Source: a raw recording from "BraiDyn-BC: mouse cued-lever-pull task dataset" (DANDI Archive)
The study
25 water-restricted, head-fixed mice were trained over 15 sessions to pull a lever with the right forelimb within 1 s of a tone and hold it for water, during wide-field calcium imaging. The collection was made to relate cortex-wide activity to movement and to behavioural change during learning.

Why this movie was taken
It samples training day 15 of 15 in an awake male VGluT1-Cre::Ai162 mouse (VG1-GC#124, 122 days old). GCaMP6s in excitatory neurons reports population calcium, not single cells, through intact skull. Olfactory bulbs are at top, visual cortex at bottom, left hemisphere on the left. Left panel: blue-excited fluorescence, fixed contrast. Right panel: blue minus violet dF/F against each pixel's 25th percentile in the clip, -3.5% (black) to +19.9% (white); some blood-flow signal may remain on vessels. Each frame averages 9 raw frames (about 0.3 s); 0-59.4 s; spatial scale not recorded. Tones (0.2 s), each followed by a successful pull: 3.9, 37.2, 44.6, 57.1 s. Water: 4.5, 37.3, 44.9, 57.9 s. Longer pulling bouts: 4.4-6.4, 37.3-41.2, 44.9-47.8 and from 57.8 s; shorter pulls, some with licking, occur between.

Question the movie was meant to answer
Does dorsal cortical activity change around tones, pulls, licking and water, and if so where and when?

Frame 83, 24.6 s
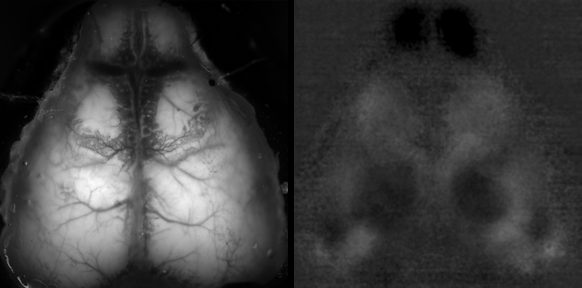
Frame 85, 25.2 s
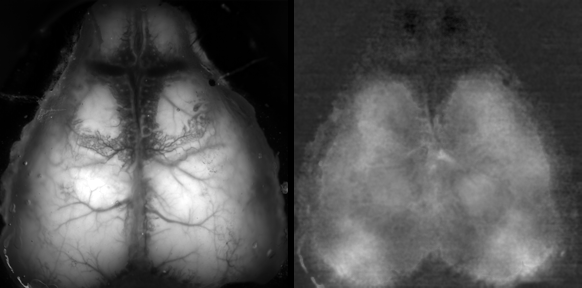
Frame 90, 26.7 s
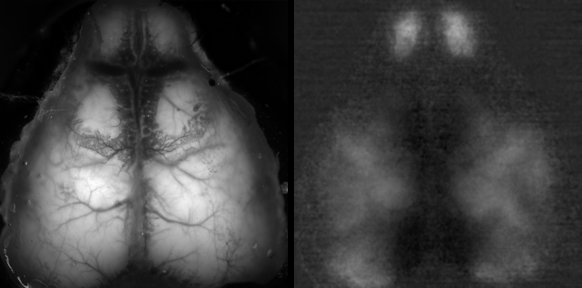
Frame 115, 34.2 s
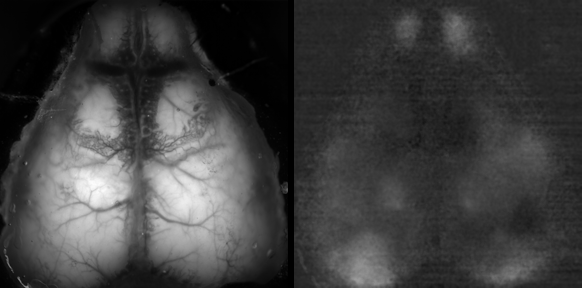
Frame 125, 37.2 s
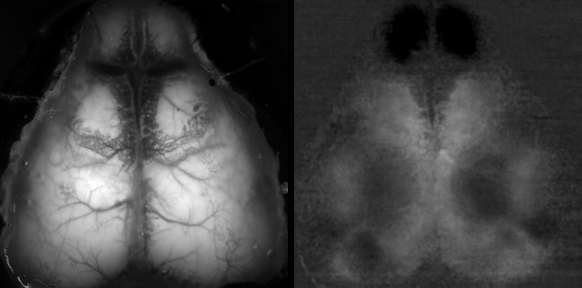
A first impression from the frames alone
A midline cortical state with low olfactory bulb signal tends to come just before pulls, cued or not. Seen: medial frontal and retrosplenial cortex form continuous bands around dim somatosensory islands at 21.0 s and 36.6-37.2 s (also at 15.0 s, before this range), faintly at 23.7 s. The bulbs are dark at these times. Pulls begin at 15.2, 21.3 and 37.3 s. At 21.0 and 37.2 s the sinus is not brighter than the bands, so a vein flare does not explain them. Known: cortex-wide calcium changes precede self-initiated lever pulls in other mice [PMC9671502]. Inference: a preparatory or arousal state, perhaps tied to a breathing pause, links retrosplenial and medial frontal cortex. Some pulls lack it, and the bulbs are low at other times too.

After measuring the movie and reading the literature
Smell centre often dim before lever pulls
In two of four mice the olfactory bulbs were usually dim just before self-chosen lever pulls (below the clip's middle value before 29 of 34), while the bright midline map seen in some frames was real but came before only a few pulls and did not reliably announce them.

The map described by the first reader is real. At 21.0 s retrosplenial cortex is at 5.6%, medial frontal at 3.0%, the hindlimb area at -1.9% and the sinus at 3.5%, so a vein does not explain it. It is present in raw blue fluorescence, and the estimated violet change has a different spatial order. Subtraction supplies about 40% of the fainter 36.6 s contrast. Frames at 15.0 and 37.2 s include the pull itself.

The claim that this state precedes pulls fails as a general rule. Midline cortex is not higher before pulls than at matched times, and rises in the last full frame before 2 of 10 uncued pulls. All 8 map frames outside pulls in this clip preceded a pull at a loose threshold, but that covers 6 of 16 pulls, is not significant at stricter thresholds, and exceeds chance in 0 of 5 other movies; in #125 and #78 only 1 of 27 such frames preceded a pull. A very similar map did appear before one pull in the same mouse's previous session.

What remains is the bulbs. Before uncued pulls their signal was below the clip median in 24 of 29 cases in #124 (three sessions) and 5 of 5 in #63, against 10 of 15 in #125 and #78. Matched for time since the last pull it was lower in 25 of 32 pulls in the first two mice (p 0.003-0.04 per movie, uncorrected; one raw-blue p is 0.057) and 7 of 12, not significant, in the others. Cued pulls in #124 and #63 also start low in 14 of 16, though the task requires a pull-free wait before each tone, and the 44.9 s pull began with bright bulbs.

Why is untested. In #124, limb cortex is low too (9 of 10 matched pulls in this clip), which suggests stillness before acting. But in #63 limb cortex was higher than at matched times in 4 of 5 pulls, and it was higher in #78, so stillness is not a general account. Reduced sniffing is plausible because bulb background signals follow sniffs, but breathing was not recorded in what we have. The authors report paws and nose moving before the lever sensor fires, and bulb and retrosplenial signals following pupil size, so early movement or arousal could explain the midline rises.

The nearest opened paper, PMC9671502, already reports less movement, a negative motor-cortex phase and informative limb cortex before self-initiated pulls. Only the bulb dip was not found there or in a limited search. Three of the four supporting movies are one mouse, and each clip is one minute.

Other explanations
(1) A specific preparatory midline network that predicts pulls: about 10%. For: 8 of 8 map frames before pulls at the loosest threshold. Against: tighter thresholds not significant, 0 of 5 other movies, 6 or fewer of 16 pulls, no mean excess.
(2) Movement begun before the lever threshold (paw, nose), overlapping the main explanation for the midline rises: about 50%; untested without video.
(3) Blood-flow correction: about 5% for the whole pattern. It deepens limb darkness; bands and bulb dip persist in raw blue. Display clipping at -3.5% understates the bulb dip (raw blue -7.0% at frame 125).
(4) Vein flare: rejected at frame 71 (sinus 3.5 < RSP 5.6%); dominates frames 52 and 126.
(5) Reduced sniffing or a breathing pause behind the low bulbs: about 50%, untested; general arousal decline is the alternative.
(6) Pull-cycle rhythm or chance: unlikely for bulbs in #124 and #63 after matching, but possible: small risk sets (1-10), uncorrected tests, p=0.03-0.04 in two of four movies. Quite possible for the midline map.

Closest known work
Nearest: PMC9671502 (opened), wide-field calcium before self-initiated lever pulls. Same: less body movement before pulls, negative motor-cortex phase beforehand, limb somatosensory cortex most informative, repeated pulls create oscillations. Differs: uncued task, no bulbs in the passages read. Left as new: only the bulb dip.
PMC12307678 (opened): same data; bulb and retrosplenial traces follow pupil.
PMC3610170 (opened): bulb background fluorescence follows sniffs even in clean air; no lever task.
PMC10120783 (opened): cortex-wide connectivity rises before spontaneous locomotion, M2 at starts and stops, retrosplenial effects inconsistent; no bulbs.
PMC13313688 (opened): early retrosplenial context signal in a whisker task; little overlap.
PMC11417025 (not opened, abstract only): proposes voluntary actions are timed by respiration.

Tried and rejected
Midline-minus-hindlimb index: significant before pulls in main (AUC 0.75), but because hindlimb is low. Reversed in #78 (p=0.027). Three state thresholds: only the loosest significant, not relied on. Midline leading hindlimb before uncued pulls: p=0.08 main, 0.04 day 14 (0.006 raw blue), none in the other four; not claimed. Cutoff of 2.5 s since last pull leaves 3-4 control frames in three movies; with 2.0 s, day 14 shows no bulb difference (AUC 0.49). A check mixed cued and uncued pulls and reused control frames, so it was replaced by the uncued, permuted test. Low-bulb runs with a pull inside or within 0.9 s: 8/10, 8/9, 8/10, 11/13, 4/9, 8/8 against shift means 6.5, 5.7, 5.7, 6.3, 4.8, 5.1 (no p computed), so low bulbs often occur at chance-like rates in main. In a check MF was higher than matched in #63 (4 of 5, p=0.041) and midline blue in #125 (p=0.043, 3 pulls): too few to use.
Processing: 0.3 s averaging blurs order by up to one frame; the per-pixel 25th-percentile baseline is constant over the clip and cannot create timing; each clip is 60 s of about 30 min, so rates may not represent sessions. No duplicate frames, little saturation. ROIs placed by hand, shifted by eye in other mice. A check failed part way and was rerun as 27.

